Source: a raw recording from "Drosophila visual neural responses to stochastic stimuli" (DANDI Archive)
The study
The authors image neurons of the motion-detection circuit in the optic lobe of living fruit flies viewing visual stimuli. They alter ion channel expression in single cell types to ask how the timing of excitatory and inhibitory inputs sets the speed tuning of motion detection. Mi1 is an excitatory medulla input to the direction-selective T4 cells.

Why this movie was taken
It is one of many recordings in the collection, which includes control flies and flies expressing the sodium channel NaChBac in Mi1. This is a female control with no manipulation listed (Mi1_ArcLD). The single panel is two-photon fluorescence (930 nm) of the voltage indicator ArcLight in Mi1, which dims slightly on depolarisation. The clip lasts 59.69 s (195 frames, about 0.31 s apart), from raw frames 5587-6366 of 8497, 4 averaged per frame. Times assume 13 Hz; a series header says 3 Hz, taken to be an error. Averaging hides fast signals, and voltage changes may be too small to see. The stimulus during this clip is not stored; stripes or uniform flicker are probably stray stimulus light. Stored frames appear already motion-corrected, so jumps or black margins can occur. 1 px smoothing, fixed contrast, gamma 0.8, enlarged 2x; no bleaching correction. Scale not recorded; orientation may be rotated or mirrored. The clip was not chosen for its content.

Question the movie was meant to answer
Does ArcLight fluorescence in control Mi1 neurons change over time during a session with visual stimuli, and if so, where and when?

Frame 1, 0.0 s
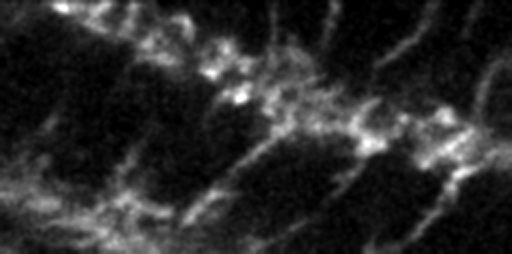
Mi1 neurons carry the ON signal (light increments) through the medulla, one cell per retinotopic column. From other work, the photoreceptor-driven neuron L1 releases glutamate, which opens inhibitory chloride channels. When light increases, L1 hyperpolarises and releases less, so Mi1 is freed from inhibition and depolarises, largely in a graded way. This is not one synapse's work: GABA receptors also contribute, and removing the glutamate-gated channel from single cell types downstream of L1 does not abolish their ON responses (PMC6845231). Mi1's dendrites lie in layers M1 and M5 (PMC7655108) and its output in M9–10, where in M10 its acetylcholine excites T4 dendrites. T4 combines this input with differently timed inhibition, so Mi1's kinetics help set which speeds T4 prefers. This unmanipulated fly gives the normal reference for cells expressing NaChBac.

ArcLight sits in the membrane and marks Mi1 here. The neurons form a continuous layer of tangled, varicose arbors, with single neurites leaving on both sides and several running toward a second arbor layer. Neurites on both sides would fit M5 as the main band, though M1 with its cell-body fibres is possible, and one frame cannot decide.

The cells' resting or stimulated state cannot be read yet. The brightest varicosities are not necessarily the most hyperpolarised, since expression, packed membrane and focus also set brightness. This frame is the baseline: depolarisation should appear later as slight dimming within these same arbors.

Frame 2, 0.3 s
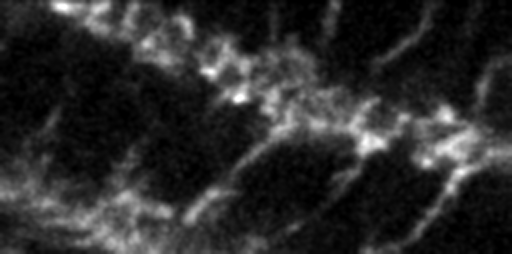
The Mi1 neurons show no voltage response that can be recognised over this 0.3 s. The main arbor layer keeps its overall ArcLight brightness to within about 1%, and the same varicosities remain the brightest.

Thin neurites above the layer look fainter, one below it seems to lose part of its course, and strands in the middle weave differ slightly. None of this needs a biological cause. Such fine processes return few photons, and their frame-to-frame scatter of roughly 6–17% is what photon counting alone predicts. Regrowth would be far too slow, and depolarisation should dim a cell's connected membrane together rather than erase one stretch. Nor do these changes show the brain moving through focus, because the section of tissue as a whole looks the same in both frames.

A small graded response in single columns, or one averaged away within the frame, could still be hidden beneath this noise.

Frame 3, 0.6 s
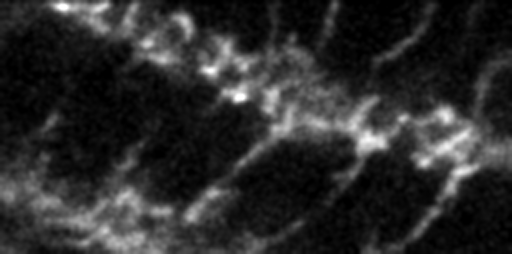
The Mi1 neurons still show no recognisable voltage response. The neurites above the main arbor layer that had looked fainter can be followed over longer stretches again, and the faint one below it regains a continuous course toward the deeper arbor. Membrane that seems to disappear and return within 0.3 s was never lost. Chance variation in the few photons from such thin processes is enough to explain it, so movement through focus is not needed.

The same holds for the arbor cluster near the end of the layer, where an oblique process looks crisper and the strands beside it weaker. Graded depolarisation would spread through a cell's connected branches and dim them together, which is not seen.

The layer's overall brightness is unchanged from the previous frame, so any polarisation shared across columns during this step is below about 1%. Responses in single columns remain undecided, because photon noise in one fine branch is as large as a sizeable ArcLight response would be.

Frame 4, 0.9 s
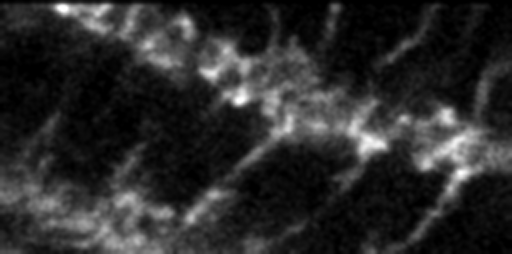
The Mi1 neurons again show no recognisable depolarisation. A black margin along the upper edge suggests that the alignment has compensated for a small shift of the tissue within the focal plane. The arbors themselves present the same section as before, so there is no sign that the brain has also moved in depth.

One columnar neurite looks blurred and dimmer just below its bright varicosity at the inner edge of the main arbor layer, while the varicosity stays bright. The neurite's change lies within photon noise, so neither a voltage difference between adjoining membranes nor a loss of focus has to be invoked. Mi1 is small and signals largely by graded potentials, so a real voltage change probably would not stop so abruptly there.

The roughly parallel neurites between the two layers fit Mi1's columnar wiring, with M5 and M9–10 as the likely pair, though M1 is not excluded. Overall brightness is about 1.5% lower than a moment ago, too little in one frame to call a shared response.

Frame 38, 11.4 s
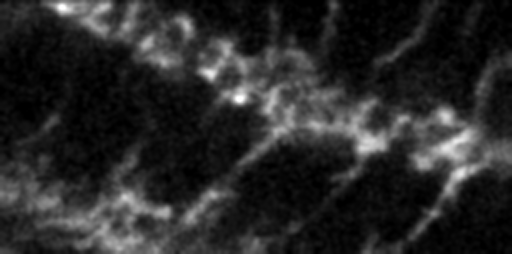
The Mi1 arbors of both layers now brighten and dim together, which is the main change of these ten seconds. Shared ArcLight brightness has settled from its starting level to about 4–5% lower, with swings on top. Within the last 0.6 s the main layer falls from about 11% above its mean to 3% below, and the deeper arbor falls with it. A depolarisation shared by all columns would look like this. But ArcLight in cultured cells loses 30–40% for 100 mV (PMC4242678), so the fall would mean roughly 40 mV in every column at once, large for a graded neuron. A change in excitation or light collection would look the same, and without stimulus times the two cannot be separated.

Separately, the section through the tissue changes for about a second near 8 s, with neighbouring processes brightening and dimming in opposite directions, then reverts. That is the brain moving briefly through focus, as fly brains do with breathing and muscle movement.

Apart from that, the same arbors, branches and neurites persist, so the cells remain structurally unchanged.

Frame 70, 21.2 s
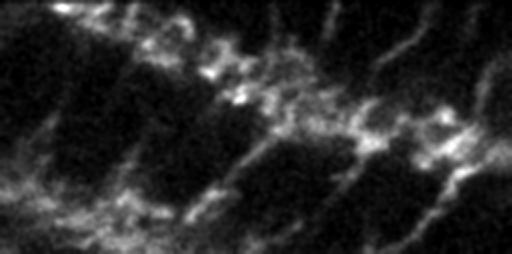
The Mi1 neurons keep the same average brightness as ten seconds ago, to within about 1% over the last three seconds, so neither bleaching nor a sustained depolarisation is accumulating. ArcLight still rises and falls by several per cent in both arbor layers together, so the shared fluctuation is continuing and its source remains open between voltage and a change in excitation or light collection.

The section through the tissue is beginning to change. It shifts for about a second near 18–19 s and does not settle back fully. The varicosity at the inner edge of the main layer, which had been slightly bright relative to the tissue as a whole, loses that excess at about the same time. Depolarisation could dim it, but its neighbours do not dim alike, so movement in depth is the better explanation. The bright top of the columnar neurite at the end of the layer is no brighter than it was at 11.4 s.

A stable average is what unmanipulated Mi1 should show if its graded responses are brief and return to rest. It would look the same if the cells were hardly stimulated.

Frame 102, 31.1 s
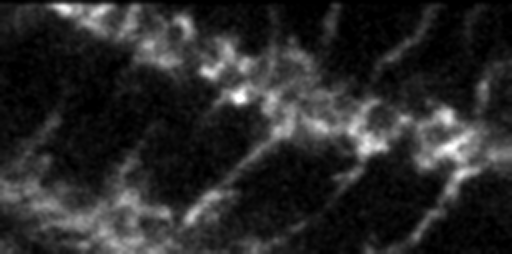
The Mi1 arbors are now sampled in a slightly different section than before, because the brain has drifted in depth over this interval. The drift is gradual, centred near 23–24 s and largely complete by 29 s, and its effects persist. The varicosity above the oblique process in the end cluster and the brightest varicosity of the layer have gained several per cent, while the top of the neighbouring columnar neurite and the upper part of another have lost several. Gains and losses lie side by side, sometimes within one process. Depolarisation or hyperpolarisation should change a cell's connected membrane in one direction, so a shift of section explains the pattern better. The arbors keep their shape, so nothing has grown or swollen.

Overall ArcLight brightness has not fallen, and is if anything 1–2% higher than ten seconds ago, which argues against strong bleaching and against a lasting depolarisation. The shared fluctuations of a few per cent continue in both layers.

A steady mean says little about Mi1's response kinetics, because brief graded signals can cancel within it.

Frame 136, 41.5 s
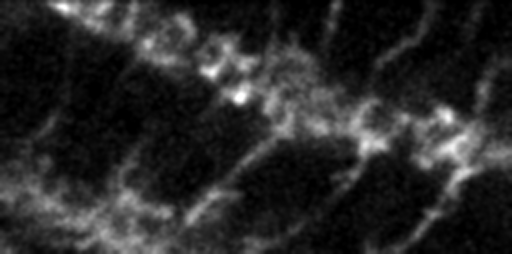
The Mi1 neurons have entered a dimmer phase. From about 36 s ArcLight has stayed mostly 4–5% below its mean, after 2–3% above in the preceding seconds, and both arbor layers dim together. This is the direction expected of a sustained depolarisation shared by all columns. But every structure dims in roughly the same proportion, whatever its layer or depth of focus, so a small loss of excitation or light collection is an equally good explanation. Mi1 responses to steady light are also transient: its calcium signal to a light step decays to a plateau within about 2 s (PMC6845231). Simple bleaching would not begin so abruptly.

The arbors otherwise present much the same section as at 31.1 s. The neurite nearest the end of the deeper arbor can be traced upward as a fine process almost to the main layer in this frame, but over several seconds it is no brighter than before, so it has not newly come into focus. Its course still supports columnar links between the layers. The flicker of the oblique process in the end cluster lies within photon noise.

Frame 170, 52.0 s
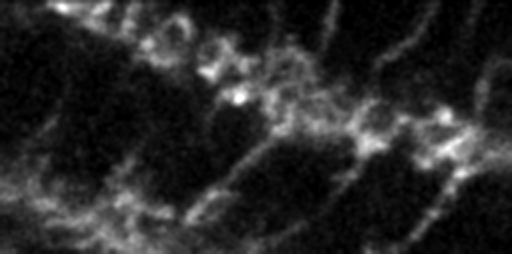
The Mi1 neurons have come through the dimmest moment so far and are back near their average. Shared ArcLight brightness sinks to about 11% below its mean at 46.8 s in both arbor layers, then recovers to average over 49–52 s. A recovery rules out bleaching as the main cause of the dim phase. A depolarisation that ends would fit, as would excitation or light collection returning to normal. The lowest point also overlaps a change of section lasting about a second, which snaps back near 48 s, so tissue movement may have contributed there. Other brief movements came without dimming, so movement alone does not explain the shared signal.

One columnar neurite looks beaded, with a compact bright knot at its top. Stressed or light-damaged neurites can swell into beads, but here the beading strengthens and weakens from one frame to the next, too fast for swelling. Normal varicosities seen through photon noise are enough.

The preserved arbors suggest that these control cells remain structurally intact, though this cannot show whether they respond normally to light.

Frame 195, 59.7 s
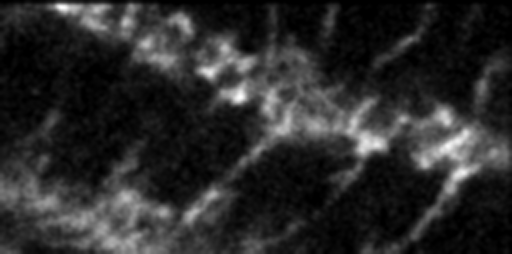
The Mi1 neurons end the minute near their average ArcLight brightness, with no depolarisation or hyperpolarisation that can be assigned to them. The last frames lie about 3% above the mean, within the shared fluctuation that both arbor layers have shown throughout. The section changes slightly in the final 0.3 s: a neurite above the main layer becomes clearer while several other structures weaken. Opposite changes in different places fit tissue movement better than a shared voltage shift, and the black upper margin again suggests a sideways correction. The columnar neurite that looked beaded at 52.0 s now looks smooth, too quick a change for swollen membrane to recover; this was only noise and sampling along normal varicosities.

Over the whole clip, then, ArcLight in these control cells does change: by a few per cent in all arbors together, and by a slow, lasting change of section between about 18 and 29 s. Neither identifies a light response. Healthy Mi1 probably returns to rest after brief graded responses, but weak stimulation would look the same. Separating them would need single-column signals averaged around known stimulus times.

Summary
Mi1 neurons relay light increments through the medulla to T4. From other work, L1 releases less glutamate when light rises, so Mi1 depolarises in a largely graded way and excites T4, although several inhibitory synapses, including GABAergic ones, share in making the ON response (PMC6845231). Mi1's kinetics help set which speeds T4 prefers.

In this control fly, Mi1 arbors form a main layer, probably M5, joined by roughly parallel columnar neurites to a deeper layer, probably M9–10. The same arbors and neurites persist for the whole minute. Thin neurites that seemed to fade, return or bead from one frame to the next did so no more than photon noise predicts, so they show neither regrowth and swelling nor movement. The brain did move in depth, however: briefly at several moments, such as near 8, 19 and 47 s, and slowly and lastingly between about 18 and 29 s.

On top of this, both arbor layers brightened and dimmed together by about 4%, with a dim phase from about 36 to 48 s. No depolarisation or hyperpolarisation could be assigned to Mi1. Brief graded responses may be hidden by averaging and noise, and weak stimulation would look the same.

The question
Partly answered. ArcLight does change over time, in two ways. First, all arbors vary together: about 5% above the mean in the first seconds, near average for most of the next half minute, about 5% below from 36 to 42 s, lowest (11% below) at 46.8 s, and back to average by 49–52 s. The fall is partly reversed, so bleaching is not its main cause, though slight bleaching is not excluded. It could be shared depolarisation or a change in excitation or light collection.

Second, individual structures change lastingly with the drift in section centred near 23–24 s. At the site of the kymograph, a varicosity at the main layer's inner edge, the membrane is brighter for about the first 19 s and then dimmer, lowest around 37–45 s. The early step fits the drift, because the layer's brightest varicosity gained about 6% relative to the tissue over the same period. The later minimum is mostly the shared dimming. Without stimulus times the movie cannot show whether Mi1 responded to light.

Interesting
1. The shared fluctuation moves both layers, and all columns in view, in nearly the same proportion, and it recurs in another recording from this fly. It does not follow the changes of section. Two other control flies differ: one has only weak, poorly shared variation, and the other mainly brief dips that come with loss of sharpness. Some swings reach 14% within 0.6 s, which would need roughly 40 mV if ArcLight behaved as in cultured cells (PMC4242678), so an instrumental cause is at least as likely as voltage. A voltage-insensitive marker imaged alongside ArcLight, with the stimulus record, would decide.

2. The middle of the main layer holds a fine, diffuse weave, whereas its flanks hold compact clusters, from 0.0 to 59.7 s. The clusters may be single columns and the weave overlapping arbors, or the layer may be cut obliquely there. The texture is clear, its cause uncertain. Sparse multicolour labelling of Mi1 with a depth stack would decide.

3. Two columnar neurites carry short side processes between the layers: one forks near the deeper arbor, and another bears a twig beneath the main layer. Both persist through the minute, so they are probably real. They might be extra synaptic sites or belong to crossing neighbours. Single-cell labelling with synaptic markers, checked against the connectome, would test this.

